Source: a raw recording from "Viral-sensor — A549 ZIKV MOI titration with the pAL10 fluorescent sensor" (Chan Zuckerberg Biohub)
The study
A viral-sensor timelapse collection. Live A549 human lung adenocarcinoma cells carrying the fluorescent Zika-virus sensor pAL10 were imaged on a Dragonfly confocal: one uninfected well and wells given Zika virus at MOI 0.2, 1 or 5, with 16 fields per condition. From general knowledge, not the record, flavivirus sensors of this kind are anchored in the endoplasmic reticulum and move into the nucleus once cut by the viral protease.

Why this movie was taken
It is one field of the no-virus control, a baseline for the infected wells; it was not chosen for what it shows. Left panel: fluorescence (GFP readout), white = pAL10. Right panel: label-free phase of the same field, one plane. 0.412 µm per pixel; 100 frames, 30 min apart, 0 to 49.5 h after the first frame. The fluorescence is a projection that may not span the whole cell depth, reduced in size, shown at gamma 0.7 with fixed contrast; the brightest parts can saturate. Bleaching, drift and focus are uncorrected. Fields of one well can overlap, so they are not independent replicates.

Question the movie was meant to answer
Without virus, where is the sensor signal in the cells, and do its location, its brightness or the cells themselves change over about two days?

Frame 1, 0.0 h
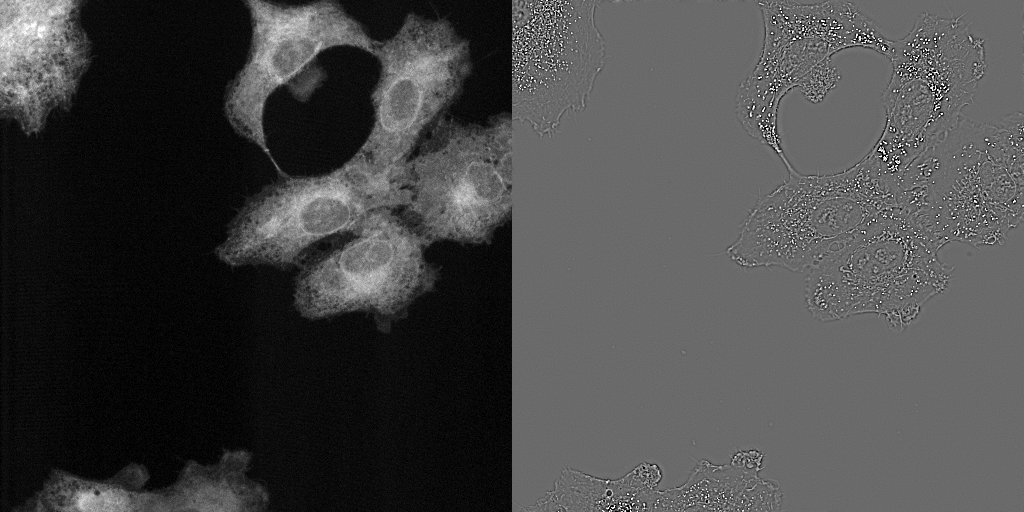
These A549 cells, a lung adenocarcinoma line, carry pAL10, which reports Zika protease activity by changing place. Sensors of this kind are normally held on the endoplasmic reticulum (ER), where flaviviruses replicate, and the viral protease cuts them so that the fluorescent part enters the nucleus. This well has no virus, so it tests whether growth, movement, division or stress can shift the signal on their own.

The sensor now looks uncut. It fills a fine cytoplasmic meshwork and outlines the nuclei with a bright rim, as expected for an ER protein, because the outer nuclear membrane is continuous with the ER. Signal is densest beside several nuclei, where ER is probably packed and the cell is thicker. Small dark gaps in the mesh are probably organelles that exclude it. Nuclear interiors are dimmer than nearby cytoplasm but not empty; ER above or below them in the projection, or a little free reporter, could explain this. One nucleus contains an inner ring, probably a fold of its envelope.

The cells are sparse, spread and attached, with ruffled, weakly labelled protrusions. Two neighbours share a thin strand across a gap, bordered by smoothly curved edges that suggest tension. The phase-visible granules are probably lipid droplets or lysosomes. No cell is visibly rounded for division or dying.

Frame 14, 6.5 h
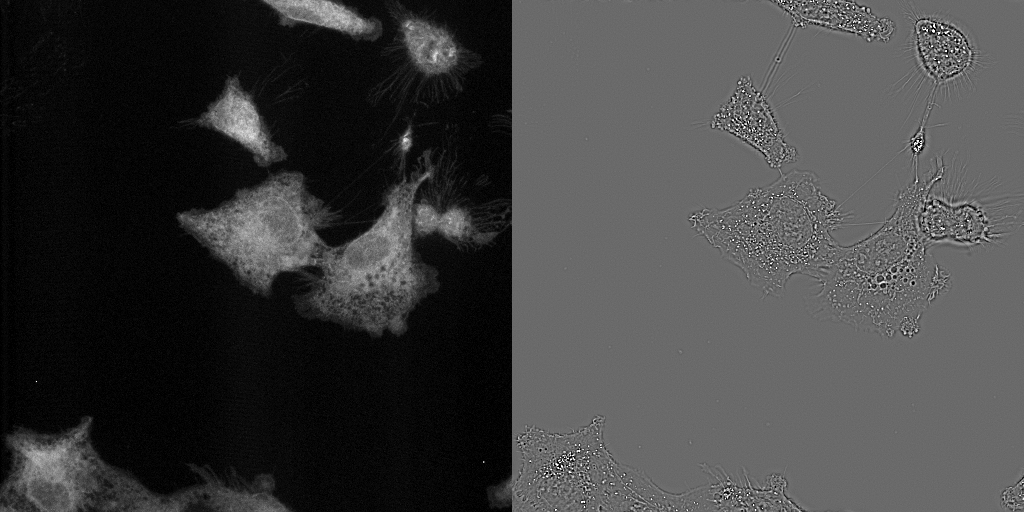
The cluster has come apart as its cells move, round up and divide, while the sensor stays ER-like. The cells first pulled away from one another, drawing contacts into thin strands, and the cell at the far left crawled out of view, leaving retraction fibres. The upper-left cell rounded up at 5.0 h with one process still anchored, and two small cells lay there by 5.5 h. At 6.5 h phase shows a thread with a central bead between them, probably a midbody, so they are almost certainly its daughters. The right-hand cell went from flat, through a contracted body with sensor around a mottled dark centre at 6.0 h, to a pinched two-lobed body at 6.5 h, most likely cytokinesis. The upper-right cell also contracted, leaving radial fibres and a beaded tether; its mottled interior makes mitotic rounding likelier than simple retraction.

The lowest cell gained round, sensor-excluding vacuoles from about 2 h, probably swollen endosomes or macropinosomes.

Flat cells' nuclei remain dimmer than the cytoplasm, with fainter rims, possibly from focus. The compact cells' brighter patches probably reflect thickness rather than cleavage.

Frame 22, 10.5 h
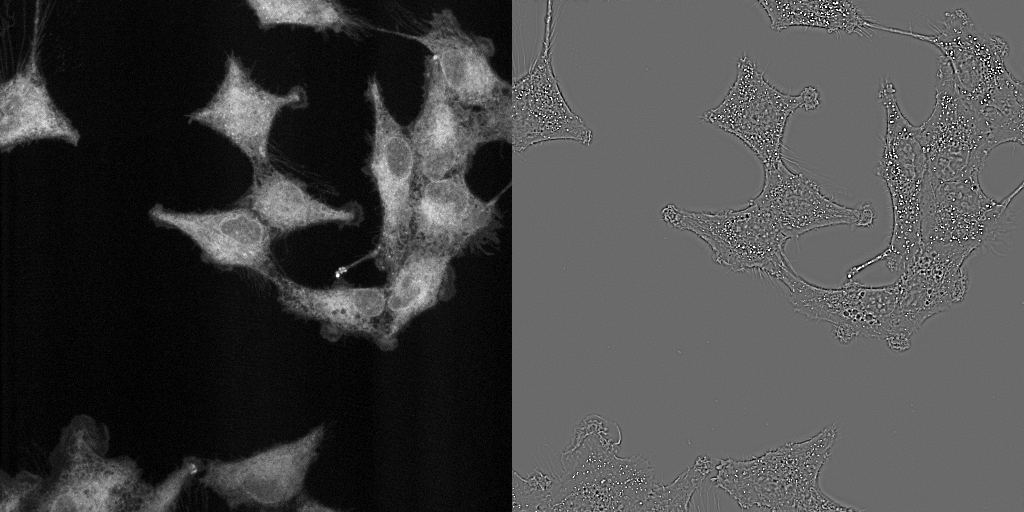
The cells are proliferating, and their offspring are re-forming a cluster without the sensor leaving its ER-like pattern. The two lobes seen at 6.5 h became two separate cells by 7.0 h and soon spread with rimmed nuclei, confirming cytokinesis. The contracted upper-right cell was in mitosis too, since two cells appear there at 7.0 h. One crept down along the old tether, then hauled in a long tail whose bright tip is probably compacted ER-rich membrane.

The vacuolated cell contracted onto retraction fibres at 9.0 h, its nuclear area mottled as if the envelope was breaking down. Two cells lay there by 9.5 h, both with vacuoles, probably shared out at division. Its left neighbour was a rounded, lobed body at 9.5 h and two cells by 10.0 h, so it divided as well. A cell at the lower edge rounded at 8.5 h, sank almost out of view and returned smaller at 9.5 h, perhaps another division.

Resolved nuclei regain rims and stay no brighter than nearby cytoplasm. Thus mitosis, which probably mixes nuclear and cytoplasmic contents, leaves no lasting nuclear signal here.

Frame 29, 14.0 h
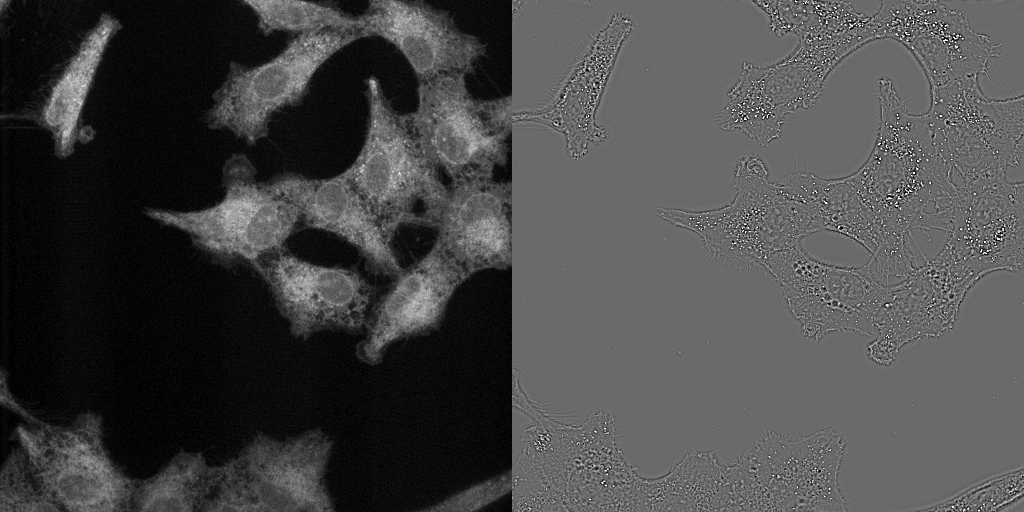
The daughters are now behaving as interphase cells, exchanging neighbours and spreading, while the sensor keeps its ER-like pattern; no clear new division or death is visible. The central cell's leading protrusion reached the elongated cell at 11.0 h, and their persisting contact closed the cluster around a cell-free gap. The cell above stretched its link to the central cell until it parted by 12.0 h, then joined the cells above. Such rapid swapping suggests weak, renewable adhesions. On the right, contacts opened again by 14.0 h, leaving fine strands.

The elongated cell finished hauling in its bright-tipped tail by 11.5 h and flattened. Sensor-bright puncta lay low in its body, then gathered around the nucleus by 13.5 h, as did its phase-visible granules. They may be lysosomes or endosomes digesting retrieved membrane, or autofluorescent granules; focus could contribute.

Nuclear rims are sharp in most spread cells, and interiors remain dimmer than the dense ER nearby. Crawling and spreading therefore do not mimic cleavage here.

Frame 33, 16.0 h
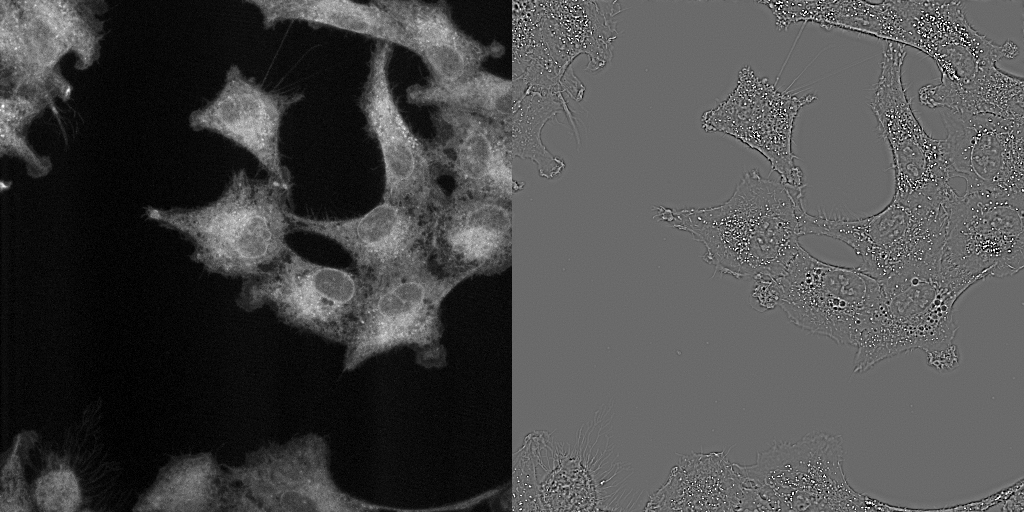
The cluster is tightening: its cells push thin, ER-filled sheets into the spaces between them, while the sensor stays ER-like. The gaps around the lower-right cell shrank from 14.5 h and were mostly covered by 15.5 h, yet the oval gap beside the central cell persists, its smooth edge suggesting tension. The puncta-rich elongated cell narrowed and sent its ruffled tip up to the cells above by 16.0 h, with puncta now strung along that arm. The upper cell lost its broad contact with its neighbours by 15.0 h, keeping only fine strands, then extended down to the left-hand cluster cell by 16.0 h, again showing renewable adhesion.

At the lower left, a spread cell has most likely entered mitosis. By 15.5 h it had contracted onto radial retraction fibres and held sensor around an irregular dark centre, probably chromosomes and spindle. At 16.0 h a smaller sphere without that dark zone remained, probably one daughter, the other lying beyond the field edge.

Several nuclei look lobed or folded, with bright envelope lines inside, probably from invagination. Interiors remain dimmer than dense nearby ER, so shape changes do not indicate sensor entry.

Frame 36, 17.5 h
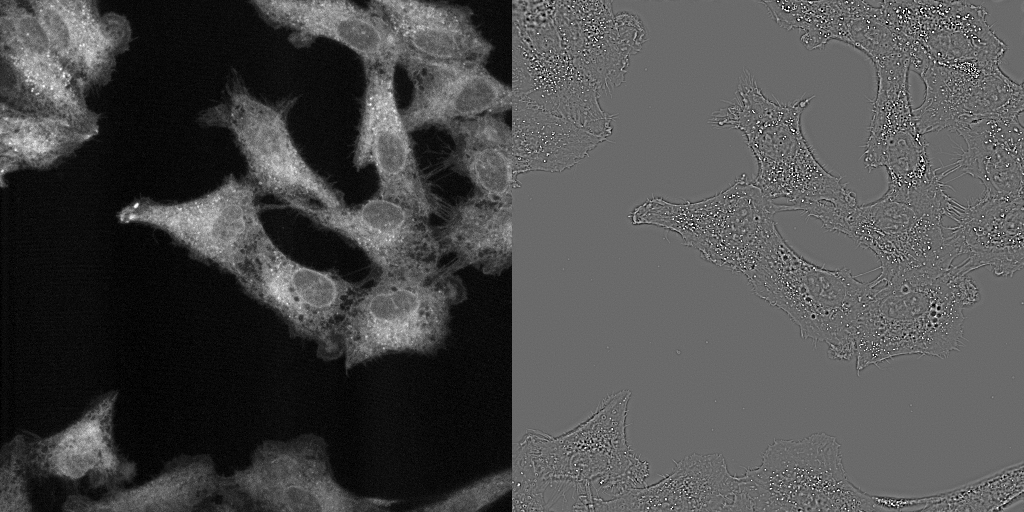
The cluster's tightening has partly reversed: contacts are being pulled open while cells make new ones, and the sensor stays ER-like. By 16.5 h the upper cell had withdrawn from the left-hand cluster cell. It crept toward the central cell and reached its arm by 17.5 h, when its fine strands to the cells above were no longer visible. The gap beside the central cell widened as the left-hand cell stretched outward, and parallel strands now span new openings on the right, probably where sheets retracted but adhesions held.

The left-hand cell's advancing, ruffled tip holds very bright sensor spots, so such tips are not confined to tails being hauled in; compacted ER-rich membrane or vesicles are possible.

The lower-left body re-spread by 16.5 h as a compact, sensor-dense cell. By 17.5 h its nucleus measures about 12 by 10 µm, against 18 by 13 µm before rounding, and phase shows parallel threads running from it to a cell at the field edge. This fits a daughter re-spreading after division, with its sister largely out of view.

Most resolved nuclei stay rimmed and dimmer than dense nearby ER. The upper cell's nucleus blurs into its cytoplasm as the cell elongates, probably from overlying ER or focus.

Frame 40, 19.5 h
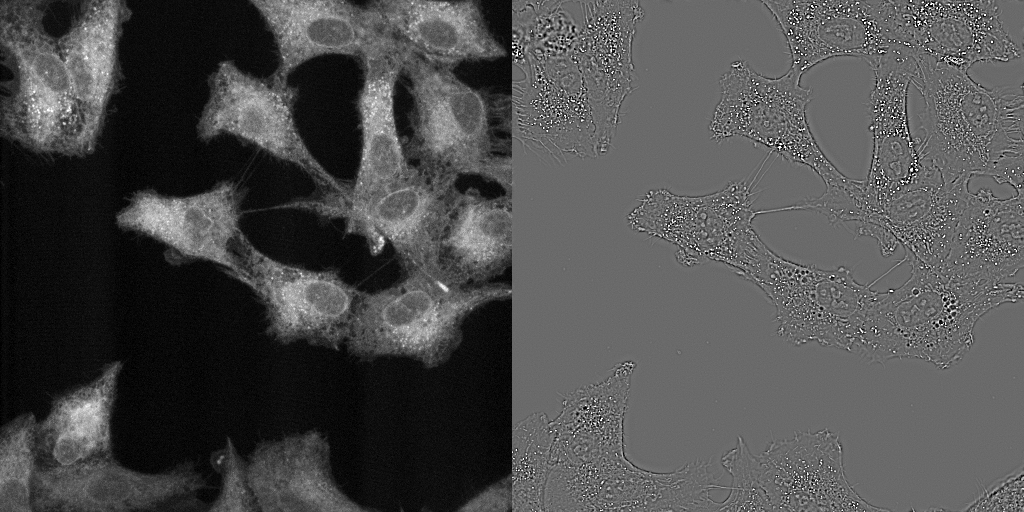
The cluster's contacts are being pulled and rebuilt again, without moving the sensor out of its ER-like pattern. As the upper cell moved away from the left-hand cell, the central cell's arm thinned to a taut strand by 18.5 h. The upper cell kept its tail on the central cell and rejoined the cells above by 19.0 h, enclosing a second smooth-edged gap.

At 19.0 h sensor-bright beads lined the central cell's lower border, in line with the upper cell's tail. By 19.5 h they had given way to a bright knob and a rod, with a thin strand between them. Probably a process stretched, beaded and retracted, compacting its ER-rich membrane; whether it belonged to the upper or central cell is unclear.

The lower-right cell's nucleus looked almost divided at 19.0 h but is one creased oval again, favouring a reversible fold. The upper cell's nucleus was sharply rimmed and dim at 18.0–18.5 h, then blurred as the cell narrowed, supporting overlying ER or focus rather than nuclear entry.

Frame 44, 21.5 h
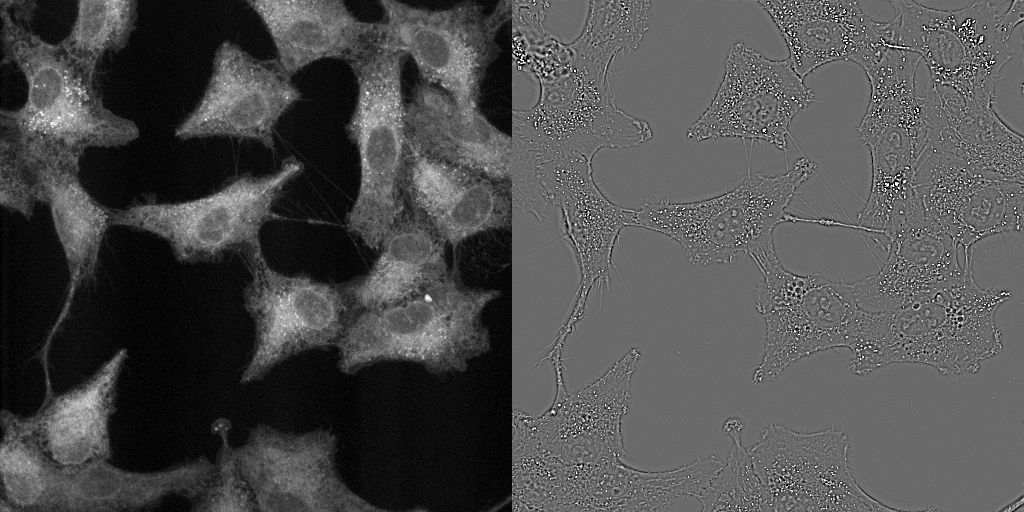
A fast-crawling newcomer bridges the cluster to the upper-left cells, while the sensor stays ER-like. It entered from the left at 20.0 h behind a broad, sensor-poor lamella, probably an actin-driven sheet with little ER. Its front moved roughly 35 µm between 20.5 and 21.0 h and met the left-hand cell. By 21.5 h it also touched the upper-left cells and the broad lamella was gone, possibly a response to contact. Its rear is still anchored near the lower-left cells, so its tail is drawn into a long strand.

The upper cell's tail to the central cell thinned, looked beaded at 20.5 h and was reduced to faint threads, joining the two enclosed gaps. The bright rod beside the lower-right cell shrank to a dot, consistent with retrieved membrane compacting.

The left-hand and upper cells' nuclei blurred around 20.5 h, then regained dim interiors and clear rims, again arguing against lasting nuclear entry. No death is evident. A thick body at the lower-left edge at 20.5–21.0 h spread into a cell by 21.5 h, which could be a division mostly out of view.

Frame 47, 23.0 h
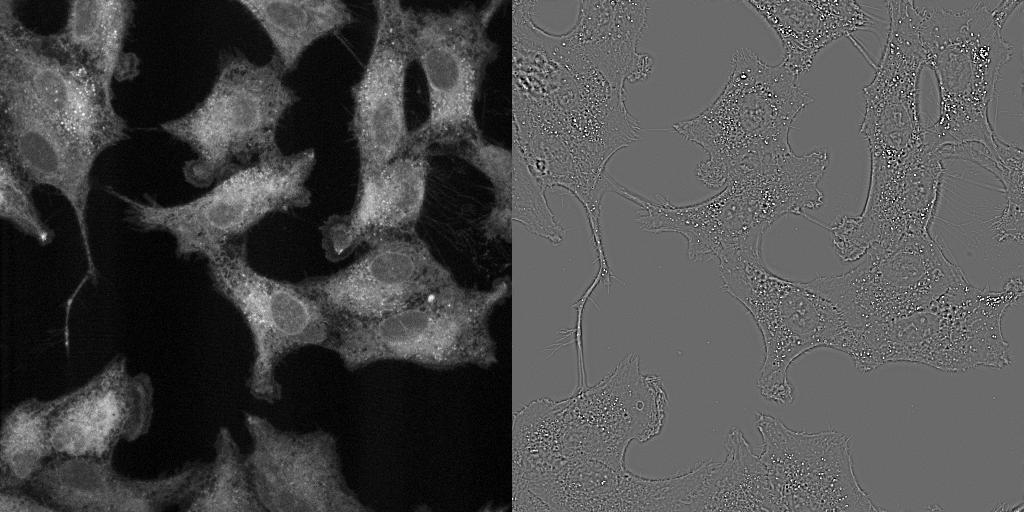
The cells are rapidly rebuilding the cluster with ruffling, probably actin-driven protrusions, while the sensor stays ER-like. A cell on the right slid inward beside its elongated neighbour by 22.5 h. By 23.0 h it had pushed a ruffled lobe into the central gap, leaving a fan of fine retraction fibres where its body had been. The taut strand crossing that gap thinned and was mostly gone by 23.0 h, the lobe now meeting its remnant.

The upper cell met the left-hand cell below through a new ruffled lobe, and a thin strand links it to the upper-left cells. The newcomer has merged into that upper-left group and nearly let go of the left-hand cell, though phase still shows its stretched tail reaching the lower-left cells. One of those now has a broad, sensor-poor ruffle.

Resolved nuclei remain dim and rimmed. Those of the upper cell and the inward-moving cell blur, probably from overlying ER as before. No division or death is evident.

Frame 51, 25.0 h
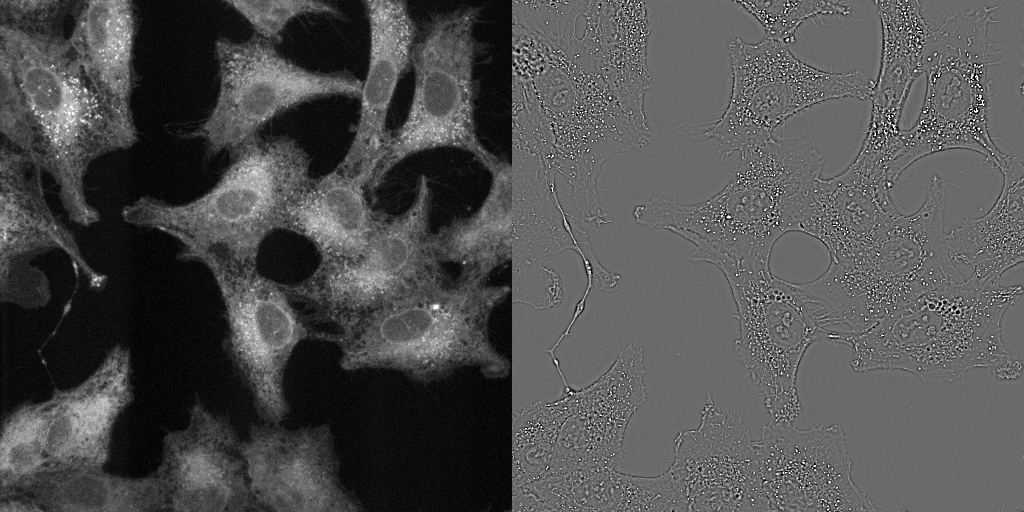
The cells have sealed the central gap into a ring and are shrinking it, while the sensor stays ER-like. The inward-moving cell's ruffled lobe reached the left-hand cell by 23.5 h, and their contact broadened as both spread ER-filled cytoplasm over the join. The enclosed gap then rounded up, narrowing from about 35 µm at 24.0 h to 26 µm at 25.0 h. Its smooth edge would fit contractile actin pulling inward, though crawling of the bordering cells could also close it.

Elsewhere contacts are traded again. The upper cell separated from the left-hand cell by 23.5 h, then extended a ruffle-tipped arm that met the elongated cell above the ring by 25.0 h. The left-hand cell lost its brief link to the newcomer's long tail, which is now thin and beaded, perhaps close to breaking.

The upper and inward-moving cells' nuclei, blurred at 23.0 h, are again rimmed and dimmer than the dense ER nearby, supporting overlying ER or focus. No division or death is evident.

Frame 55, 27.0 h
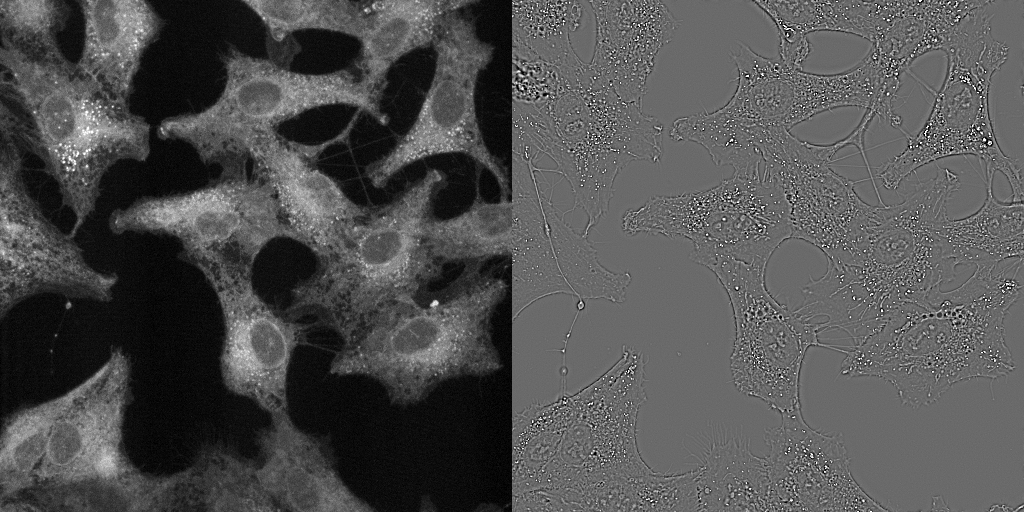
The cluster has stopped closing its ring and is partly reopening it, while the sensor stays ER-like. The gap narrowed further, to about 24 by 18 µm at 25.5 h and barely less at 26.0 h, but by 27.0 h it measured about 30 by 24 µm. The sheet closing its lower right side has frayed into strands spanning a new opening. Ongoing pulling by the bordering cells probably overcame any closing force, so the earlier shrinkage was not committed closure.

The inward-moving cell, which borders the ring above, lengthened and sent an arm up to the upper cell by 26.5 h. Their contact broadened, while the left-hand cell drew its body back from both. The puncta-rich elongated cell above moved away, stretching its lower arm into a forked tether by 27.0 h; taut threads crossing the opening suggest adhesions that held. The newcomer's tail is now a knob and faint beads, though whether it has snapped is unclear.

Most resolved nuclei remain rimmed and dimmer than dense nearby ER; the inward-moving cell's blurs as it stretches, as seen before. No division or death is evident.

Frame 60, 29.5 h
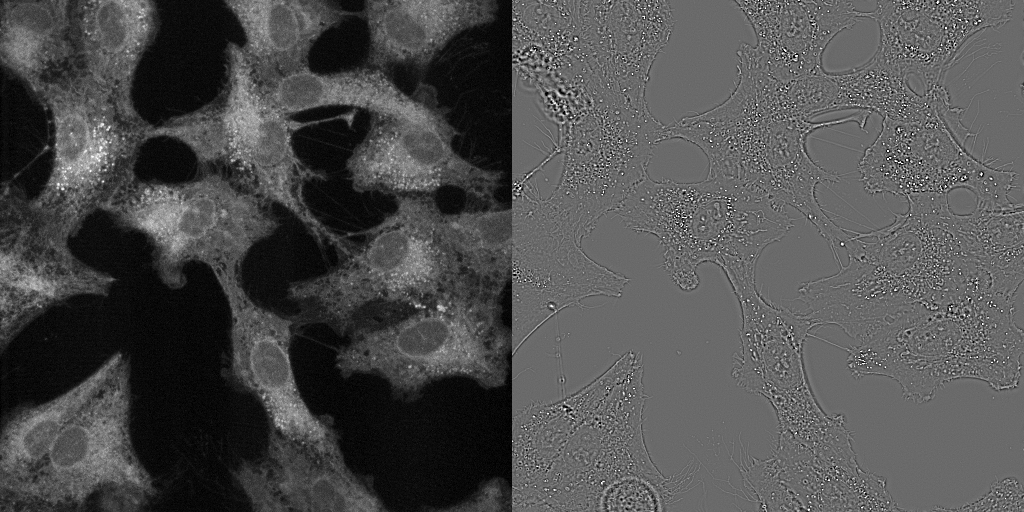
The ring has come apart as the inward-moving cell turns and crawls away, while the sensor stays ER-like. This cell drew back toward the upper cell from 27.5 h, leaving its contact with the central cell as parallel strands at 28.0 h and a few branched tethers by 29.5 h. Adhesions at the ends probably held while the sheets between them retracted. The gap grew to about twice its area at 27.0 h.

New contacts form meanwhile. The upper cell's ruffled arm met a triangular cell on its right by 28.5 h, then slid along it. The triangular cell broadened and put a sensor-poor ruffle into the gap at 29.0 h, withdrawn by 29.5 h, so this was a brief exploratory protrusion. The left-hand cell joined the upper-left group, closing off a new gap.

Sensor-bright puncta now sit on one side of the nucleus in the triangular and central cells, possibly lysosomes near the centrosome. A round, out-of-focus body at the lower edge, without matching sensor signal, is probably a floating cell or debris.

Most resolved nuclei keep rims and do not outshine the dense ER.

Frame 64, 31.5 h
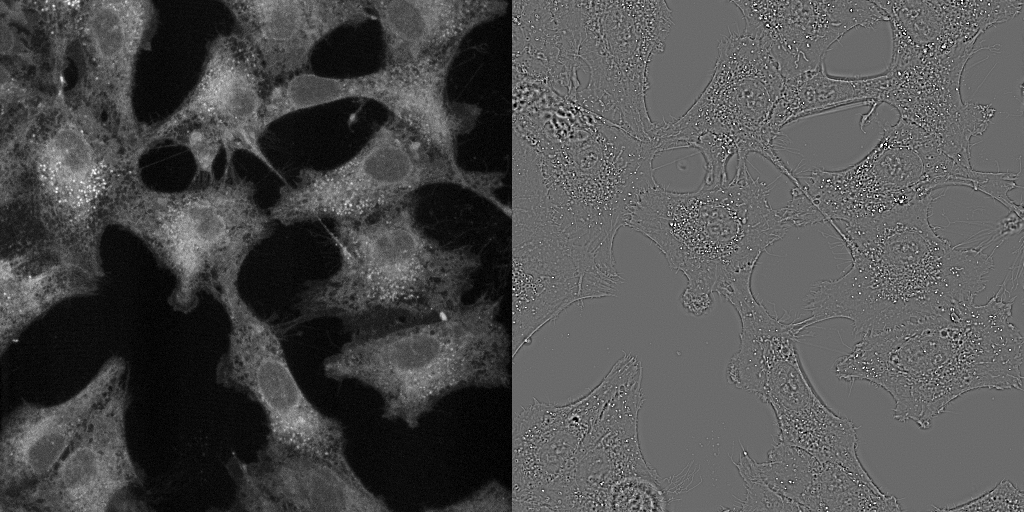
The cluster is re-knitting around a new bridge while older tethers stretch or break, and the sensor stays ER-like. As the inward-moving cell kept drawing back, its branched link to the central cell had become essentially one taut strand by 30.5 h. A bright, splayed tip at its far end by 31.0 h suggests an adhesion held there and ER-rich membrane piled up. The triangular cell then crawled along or across this strand and met the left-hand cell by 31.5 h, so the strand now seems to run beneath or over it.

The thin strand spanning the opening under the upper cell parted between 30.0 and 30.5 h, leaving bright-tipped stubs. One persists at 31.5 h, fitting the idea that recoiling processes compact their ER membrane. The inward-moving cell also shed its broad contact with the left-hand cell, leaving lobes and strands.

The upper cell's squeezed nucleus nearly matches nearby cytoplasm but does not outshine it, probably from overlying ER or a little free reporter. No division or death is evident.

